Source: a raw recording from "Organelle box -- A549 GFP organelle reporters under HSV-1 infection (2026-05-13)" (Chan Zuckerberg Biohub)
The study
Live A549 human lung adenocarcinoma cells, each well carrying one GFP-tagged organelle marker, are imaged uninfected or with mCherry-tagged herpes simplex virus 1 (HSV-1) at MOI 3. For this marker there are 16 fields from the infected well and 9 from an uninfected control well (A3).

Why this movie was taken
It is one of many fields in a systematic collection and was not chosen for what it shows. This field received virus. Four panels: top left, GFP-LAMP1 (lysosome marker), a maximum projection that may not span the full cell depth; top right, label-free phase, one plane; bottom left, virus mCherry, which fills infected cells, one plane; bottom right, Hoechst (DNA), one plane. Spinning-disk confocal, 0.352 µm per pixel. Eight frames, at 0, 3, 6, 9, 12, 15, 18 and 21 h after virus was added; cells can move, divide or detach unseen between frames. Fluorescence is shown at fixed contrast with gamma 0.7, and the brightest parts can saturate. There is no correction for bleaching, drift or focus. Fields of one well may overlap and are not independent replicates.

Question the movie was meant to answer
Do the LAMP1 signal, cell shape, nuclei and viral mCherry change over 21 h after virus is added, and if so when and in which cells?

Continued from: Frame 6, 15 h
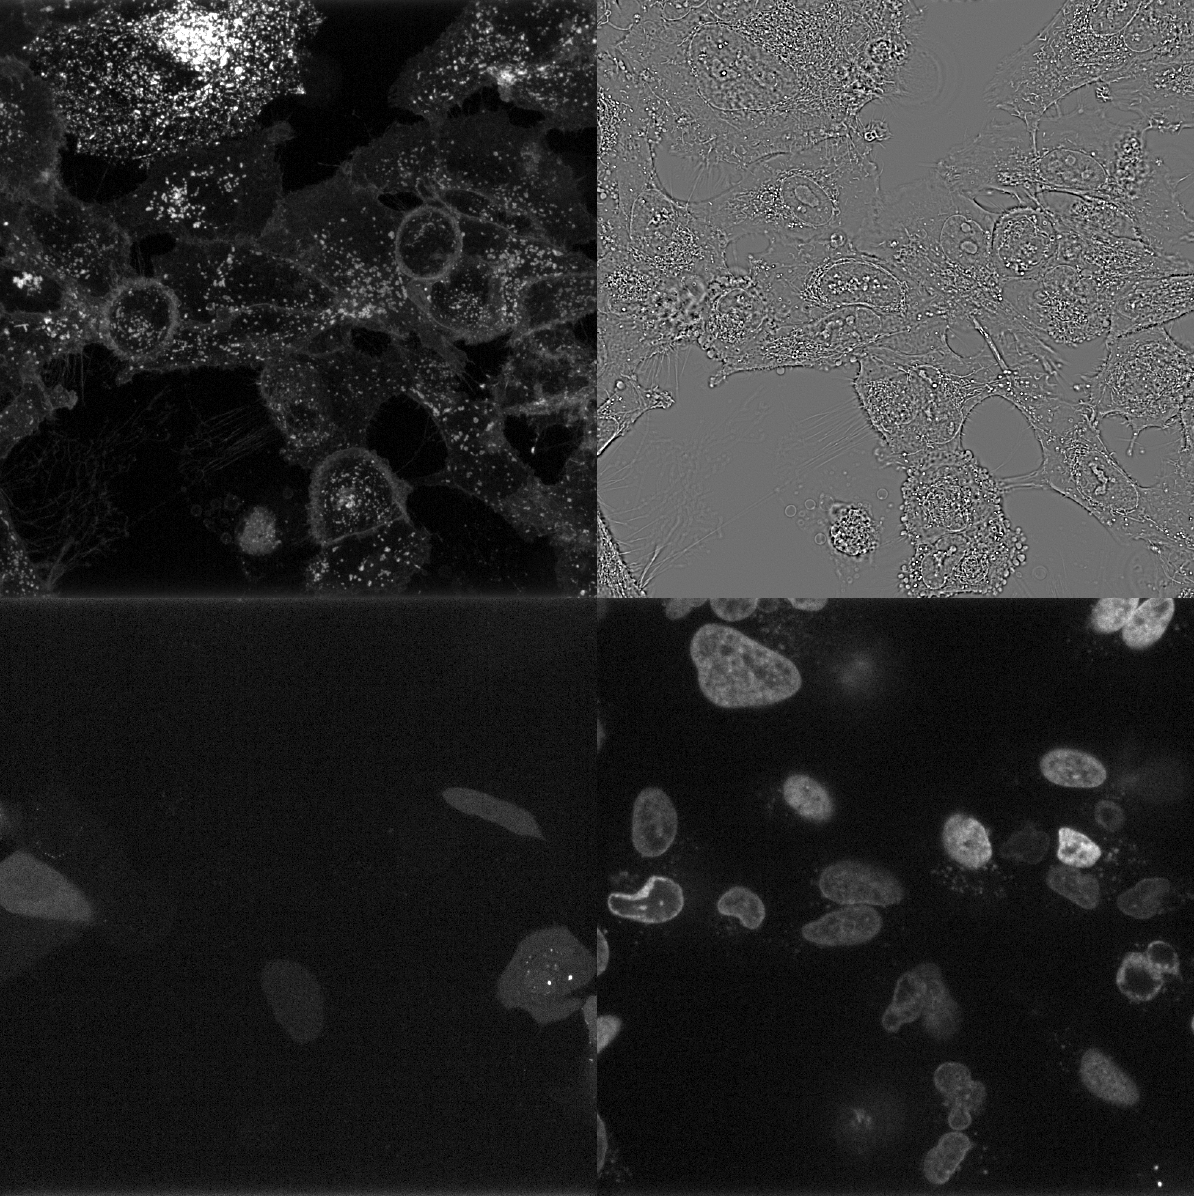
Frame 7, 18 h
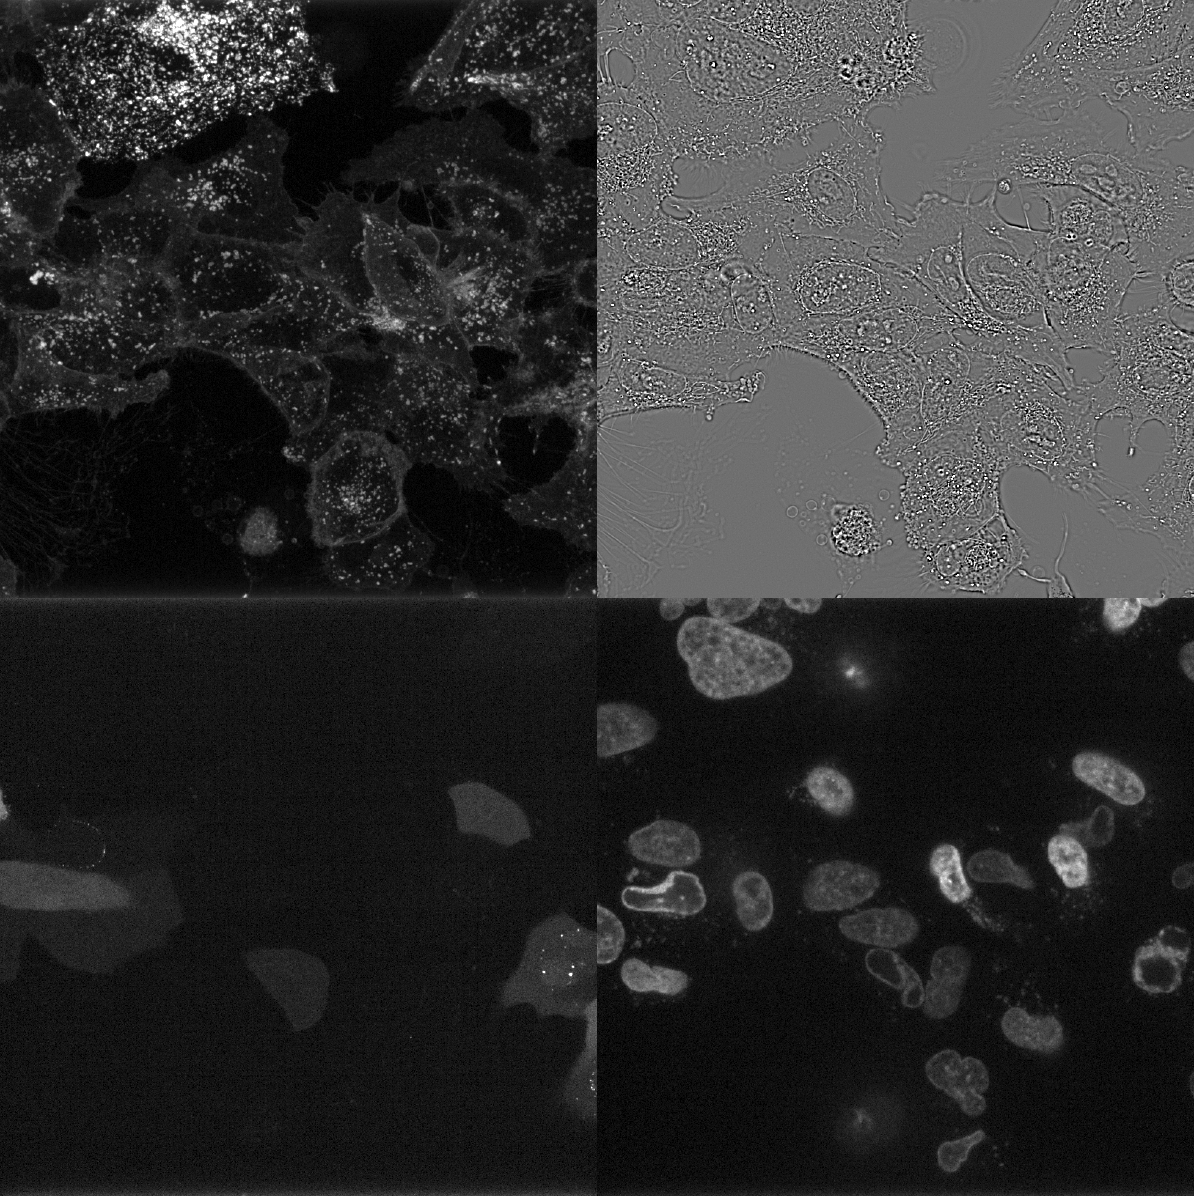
HSV-1 is now hollowing further nuclei, while infected and uninfected cells still spread and move. The central mCherry-positive cell shows the clearest step: its folded nucleus has become two thin-rimmed lobes with dark interiors, consistent with replication compartments pushing chromatin outward. In the upper-right cell, the small ring-like nucleus has stretched into a teardrop as the cell itself broadened, so infection has not simply made it shrink. The compact right-hand cell has also broadened, keeping its hollow lobes and bright mCherry puncta; the positive neighbour below it now contains more puncta. At left, the arc of tiny puncta around the smooth nucleus has brightened, in a cell whose diffuse mCherry is still weak; particles at the nuclear rim remain unproven.

Of the three cells rounded at 15 h, two have flattened again, so rounding was neither terminal nor specific to infection. The left one's nucleus now lies in an area as mCherry-positive as its lower-left neighbour. It may have switched on strongly, lie under that neighbour, or have fused with it. The lowest stays compact with central LAMP1 puncta.

The very bright, mCherry-negative LAMP1 cell has dispersed most of its dense lysosome cluster since 15 h, filling its periphery more evenly. Across infected cells, LAMP1 still shows no shared change.

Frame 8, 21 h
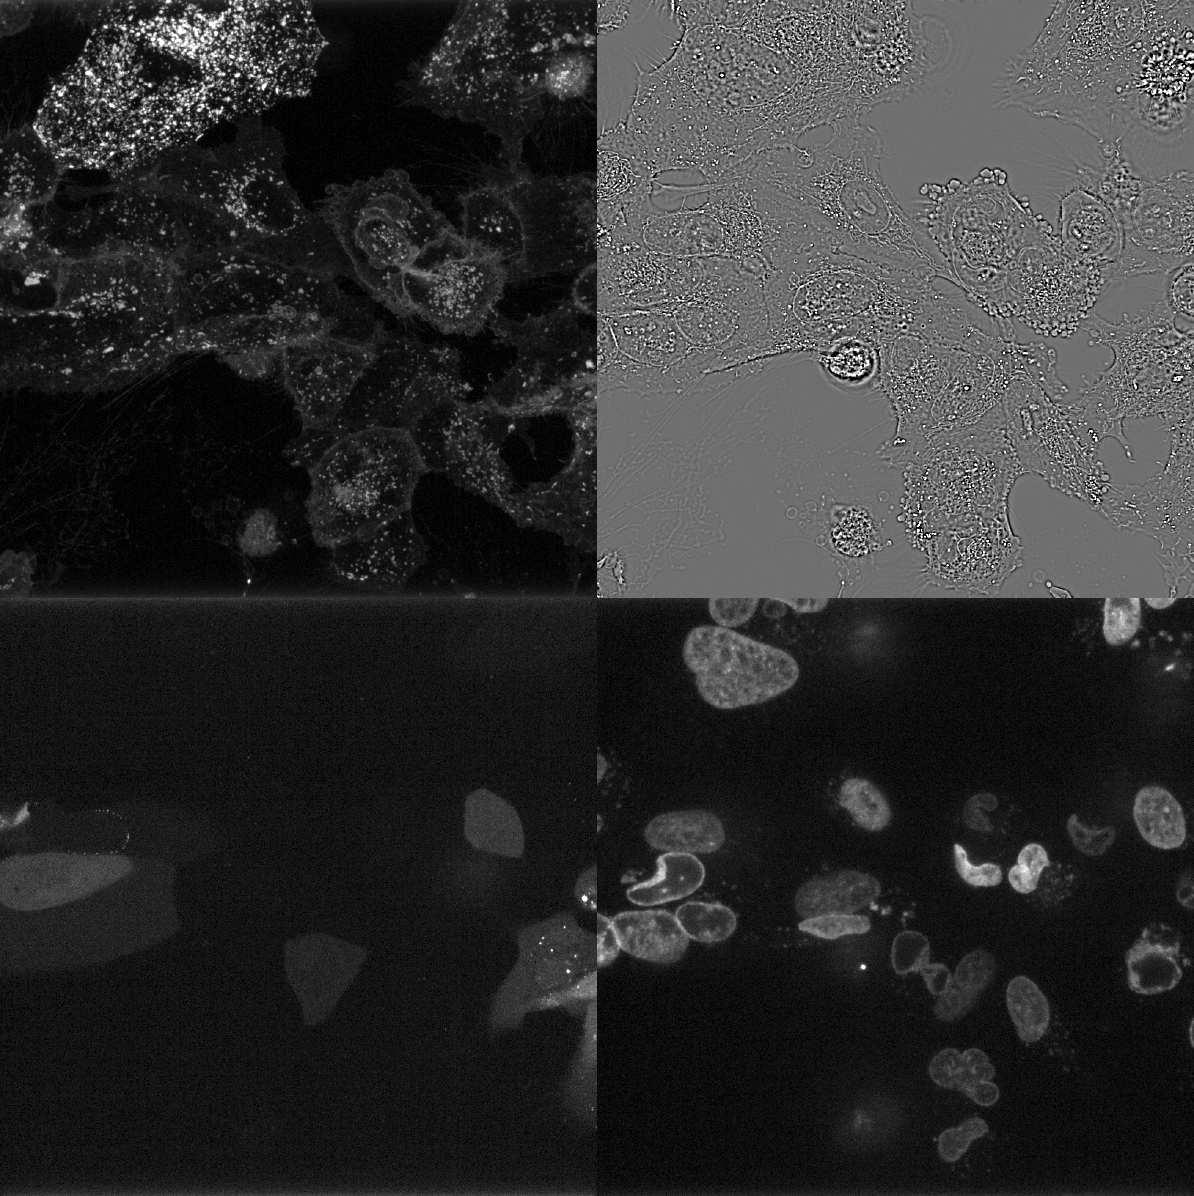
HSV-1 continues to remodel nuclei, but the sharpest change is collapse of neighbouring cells with little or no mCherry. In the right-centre group, cells have contracted and blebbed along their edges. Surface LAMP1 outlines them, and their nuclei are bent into crescents. Strong actomyosin contraction probably drives this; early infection or dying neighbours could trigger it, but similar marginal blebs were present at 0 h. The adjoining mCherry-positive cell has also rounded, its hollow nucleus now curved.

At left, three nuclei with touching rims now lie in one evenly mCherry-positive area with no LAMP1 border between them, and chromatin in one of them lines a darker interior. A separate unlabelled cell bordered this area at 18 h. Cell fusion, which HSV-1 glycoproteins can drive (PMC10892784), would explain this, but overlap or migration could too. The central cell's two hollow lobes have rounded out, consistent with further replication-compartment growth. The mCherry arc at left moved with its nucleus, strengthening a nuclear-rim association without identifying the puncta.

A refractile round body with one tiny DNA spot at the lower gap, and a granular one with DNA fragments at upper right, are probably dying cells. The lowest compact cell is flattening. LAMP1 remains mostly punctate, and mCherry-positive and negative cells do not differ in it.

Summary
A549 cells crawl, spread and contract by actomyosin while motors move their LAMP1-positive lysosomes. HSV-1 adds a nuclear programme: its genome replicates in compartments known to push host chromatin outward (PMC6832731). From 0 to 3 h the sheet closed its gaps without detectable mCherry. By 6 h some cells were retracting, leaving LAMP1-positive fibres, and one rounded cell carried a trace of mCherry. Its mCherry was clear at 9 h, with a weak left-edge patch, and several separate cells were positive by 12 h. Chromatin in some of these cells moved to the nuclear rim, partly at 9 h at the left edge and clearly from 12 h, growing through 21 h, consistent with replication-compartment growth. Meanwhile, many cells without detectable mCherry rounded, respread or migrated, and the lower gap reopened widely by 15 h. At 21 h a right-centre group contracted and blebbed, its nuclei bent. LAMP1 stayed mainly punctate throughout.

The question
This movie, set against control fields, answers in part. Viral mCherry rises in a minority of cells: marginal at 6 h, clear at 9 h and in many cells from 12 h. Nuclei change most convincingly: mCherry-positive left, right and central cells acquire chromatin-lined, hollow nuclei between 9 and 21 h, and no comparably hollow nucleus was found in three uninfected fields.

Cell shape also changes at the level of the well. Cells covered 92% of this field at 3 h and 57% at 21 h, and two sister fields also thinned, from 93–95% at 0 h to 64–67%, while three uninfected fields rose over 21 h from 59–78% to 71–96%. The loss of cover is therefore probably due to infection, although individual rounding or blebbing, which is often reversible and occurs in mCherry-negative cells, cannot be assigned.

LAMP1 clumping, rings and clustering occurred in single cells, and puncta do not differ between mCherry-positive and negative cells here. Between wells they do: from 0 to 21 h puncta contrast fell about 35–45% in the uninfected fields but only 10–20% in the infected ones. Infection may preserve the signal, but a well difference in focus, density or reporter expression could too. One well per condition and 3 h intervals limit the conclusion.

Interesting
1. An arc of mCherry puncta borders a left-hand nucleus from 12 to 21 h, brightening and moving with it, in a cell with little diffuse mCherry. These could be capsids docked at the nuclear envelope, or reporter aggregates. The association is fairly sure, the identity uncertain. Capsid and nuclear-pore staining, with confocal stacks, would test it.

2. Over half of the nuclei lie in cells without detectable mCherry at 21 h, although MOI 3 predicts about 95% receive virus if the titre holds for A549. In human fibroblasts an MOI of 2, titred on Vero cells, made only about half the cells express ICP4 (PMC6570482). Entry may be inefficient, infection may be restricted, or the reporter may be too dim. The shortfall is clear, the cause unknown. ICP4 or ICP8 staining and viral-genome FISH in the same cells would separate these.

3. The very bright LAMP1 cell, mCherry-negative with a huge nucleus, held a dense lysosome cluster at 12 and 15 h that had largely dispersed by 18 h. Outward transport may have increased, perhaps with nutrient or stress signalling; moderately sure of the dispersal, though saturation hides detail. Faster imaging and Arl8 or kinesin-1 knockdown would test it.

